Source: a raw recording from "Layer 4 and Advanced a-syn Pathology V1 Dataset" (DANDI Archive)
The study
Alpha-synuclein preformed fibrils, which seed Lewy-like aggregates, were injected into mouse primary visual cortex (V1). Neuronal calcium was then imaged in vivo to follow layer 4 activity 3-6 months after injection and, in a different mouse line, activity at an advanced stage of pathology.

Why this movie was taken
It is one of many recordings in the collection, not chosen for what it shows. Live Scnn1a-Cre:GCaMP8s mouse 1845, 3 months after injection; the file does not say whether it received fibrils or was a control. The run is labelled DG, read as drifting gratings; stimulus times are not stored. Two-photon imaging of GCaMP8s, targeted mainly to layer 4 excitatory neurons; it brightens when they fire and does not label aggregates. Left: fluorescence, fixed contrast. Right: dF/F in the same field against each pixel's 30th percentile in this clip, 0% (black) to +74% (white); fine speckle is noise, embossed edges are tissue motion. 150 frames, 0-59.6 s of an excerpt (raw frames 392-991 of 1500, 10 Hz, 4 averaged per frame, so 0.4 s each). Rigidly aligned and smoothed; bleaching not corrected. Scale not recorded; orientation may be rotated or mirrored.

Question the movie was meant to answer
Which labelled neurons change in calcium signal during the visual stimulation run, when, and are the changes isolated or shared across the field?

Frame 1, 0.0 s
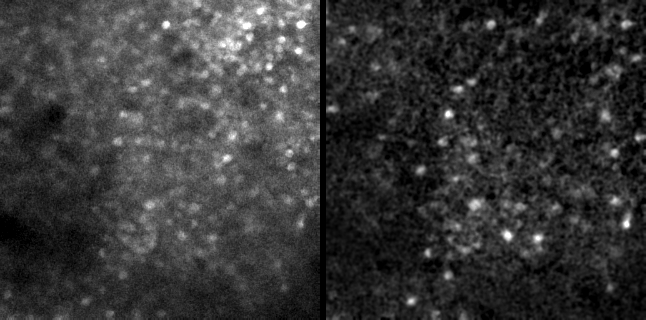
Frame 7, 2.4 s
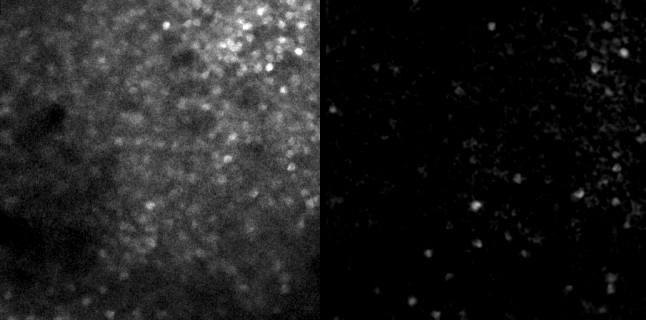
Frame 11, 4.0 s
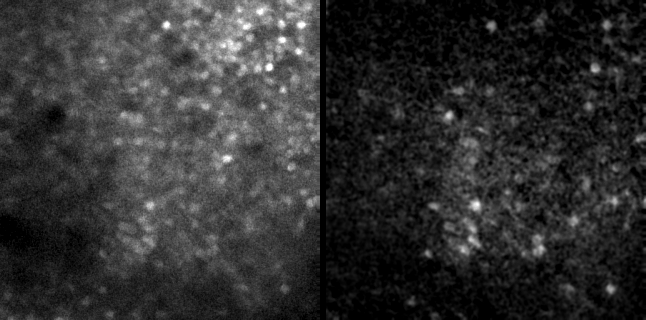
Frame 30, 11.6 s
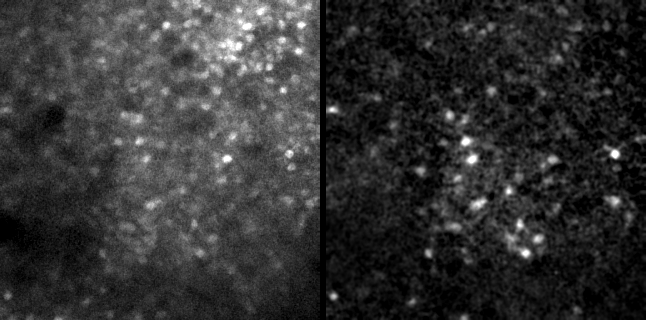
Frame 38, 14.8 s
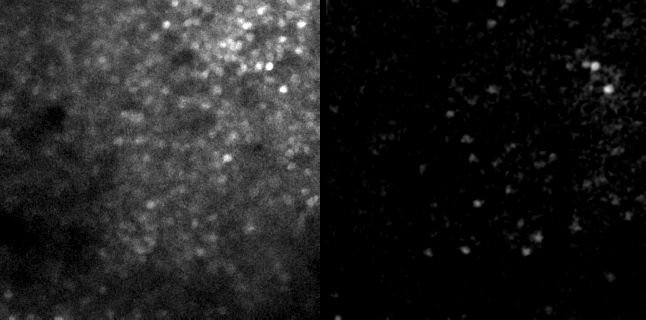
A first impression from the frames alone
The layer 4 field may alternate between two multi-second states, with one set of cells at about 0-16 and 25-31 s and another at about 18-24 s and after 32 s. Seen: the central persistent neuron, the lower-corner neuron and the small lower group stand out repeatedly at 0-16 s and 25-31 s, and are weak or absent at about 18.4-23.6 s and after 32 s. The lower field-edge neuron shows nearly the reverse timing (18-24 s, then from about 37 s). In raw fluorescence a diagonal process-like line and an open ring of cells in the lower field appear more distinct in the second state, including at 18-24 s, so the fine pattern may have changed and returned once before the lasting change near 31-33 s. Inference: either the focal plane moves between two depths, or the network switches ensembles, for example with running or arousal. The notes treat 31-33 s as the first such change; an earlier reversible visit would alter how the long dip and several 'recruitments' are read.

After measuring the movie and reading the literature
Visual neurons drop out briefly, then return
In one minute of mouse visual cortex imaging, many cells active early (69 of 102) were quieter for about six seconds than just afterwards and later stayed low, while the tissue image hardly changed, so a large shift of focus is unlikely; but the lull was not the late pattern, and the chosen time windows make the switching itself unproven.

Against the claim first: the windows were chosen from these data, and a leave-and-return score searched over all windows is not above either null (p = 1.0; p = 0.84). With the windows fixed, the surrogate that keeps cell correlations gives p = 0.035 and 0.05. What follows describes one clip.

The alternation is partly there; "two states" are not. Of 205 active cells, 102 were more active in the first 16 s than after 35 s, 35 the opposite, 68 neither. Labelled by those periods alone, 69 of 102 early cells were lower at 18-24 s than at 25-31 s, and 25 of 35 late cells higher. Among named cells, the lower group and the edge neuron fit. The central neuron does not alternate, and the corner neuron is low only at about 21-23.6 s and returns near 50 s.

The lull is not an early visit to the late pattern: its cell pattern correlates -0.10 with the late one, 10 of 35 late cells clearly join, and 28 other cells peak there.

A large focus change is unlikely. Outside active cells, 18-24 s agrees with the start at 0.990 and with the late period at 0.989. Adding 10% foreign texture would lower the first to 0.983-0.984, and 20% to about 0.96. This mask does not depend on how much pixels changed. Against my reading, a raw template score puts 18-24 s midway and two dimmed cells look broader then and later. A micron-scale shift is not excluded; there is no z-stack. The diagonal line is present throughout (1.54-1.63), and probably looks clearer when the bright cells at its ends are dim (inference).

A 4 s rhythm in four of six movies, close in phase from the start of acquisition, is probably the grating cycle (inference). Early-group recoveries fall near it but lock no better than the best other period, and no trial order repeats. Groups staying high for 14 s or low for 28 s point to slow gain, arousal, running or adaptation; none was recorded, so cause is untested.

Coordinated slow components occur in 5 of 5 other movies, one barely; leave-and-return above null in 2 of 5. Averaging or alignment would not create these group changes, but the excerpt defines early and late. Opposing groups over seconds are in print for cortical slices. The source paper was not found. The value is mainly in weakening the focus explanation.

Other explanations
Shares sum to 100% with the 70% above.
1) Focal-plane movement, 8%. For: a raw late-minus-early score goes from about -0.7 to +0.8 with 18-24 s midway, even at matched brightness; two cells look broader at 18-24 and >=35 s (rms radius 2.48/2.80/2.25/3.00 and 2.13/2.53/2.07/2.52 px), though both are then dim and the estimate takes in background. Against: agreement 0.987-0.995 outside active cells. Adding 10% foreign texture lowers 0-16 vs 18-24 to 0.983-0.985, and 20% to 0.956-0.964, with masks re-derived after injection or with cells cut out, and in two directions. No regional lateral shift above 0.1 px. Edge cell 2.25-2.30 px throughout. Limit: a 5% admixture shifts values by only ~0.002, the texture is a shifted surrogate, and a micron-scale shift is not excluded.
2) Grating identity as the main cause, 10%. Against: early group stays high ~14 s and low >28 s, several cycles; no trial lag repeats.
3) Two discrete network states revisited, 10%. Against: r = -0.10 with the late pattern; searched scores not above null.
4) Bleaching or slow baseline loss as main cause, 2%; level falls 0.210 to 0.190 but cells return at 24-31 s.
Fibril effect: not testable, group not stored.

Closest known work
Nearest: PMC5766587 (opened at passages): two anti-correlated networks at timescales of seconds. Same: opposing groups over seconds. Differs: isolated mouse S1 slices, electrodes, groups in different layers. Left as new here: only an example in living V1, targeted to layer 4, in one clip. 
PMC11015011 (opened at passages): V1 gratings activate one set and inactivate another; differs: layer 2/3, stimulus-locked, 2 s gratings. 
PMC5030095 (opened at passages): locomotion responses of layer 4 V1 neurons like those of layer 2/3; differs: running measured, no alternation. 
PMC8376248 (opened at passages): stable and transient V1 ensembles; differs: layer 2/3, weeks. 
PMC7318612 (opened at passages): z-motion of microns in awake V1 alters apparent signals, mainly in boutons; basis of the focus rival. 
PMC8643497 (opened at passages): fibril-seeded S1, correlations raised during whisking, not at rest; differs: area, injection site, no alternation.

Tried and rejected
Raw late-minus-early template score: puts 18-24 s midway, against my reading, but correlates with global brightness within 0-16 and 25-31 s (r = -0.63), so not taken as depth. First tissue mask was chosen by low change, which could hide a focus shift; repeated with cells cut out and with the mask re-derived after injection, same answer. First line-contrast trace was contaminated by cells at its ends, replaced by a straightened strip. Quiet-frame comparison: 3-10 frames per epoch; 16-24.5 s agreed about equally with all epochs, 0.934-0.940, so uninformative. Trial order and cross-movie trial similarity: nothing consistent; isolated high values (0.76, 0.80) with other5 were not reproduced across pairs. Centre-low/top-right neuropil ratio: falls after 31 s, dips at ~20 s, recovers at ~50 s; not pursued. Independent-shift p < 0.002 for the chosen windows is not relied on.
Processing: averaging four frames cannot create multi-second group changes but hides fast events and brief z-jerks. Right-panel baselines (30th percentile) shape which cells look "on"; I used the raw panel. The 60 s excerpt sets what counts as early and late, and fixed contrast can clip bright cells. Rigid alignment leaves up to ~0.5 px frame jitter, corrected before measuring.

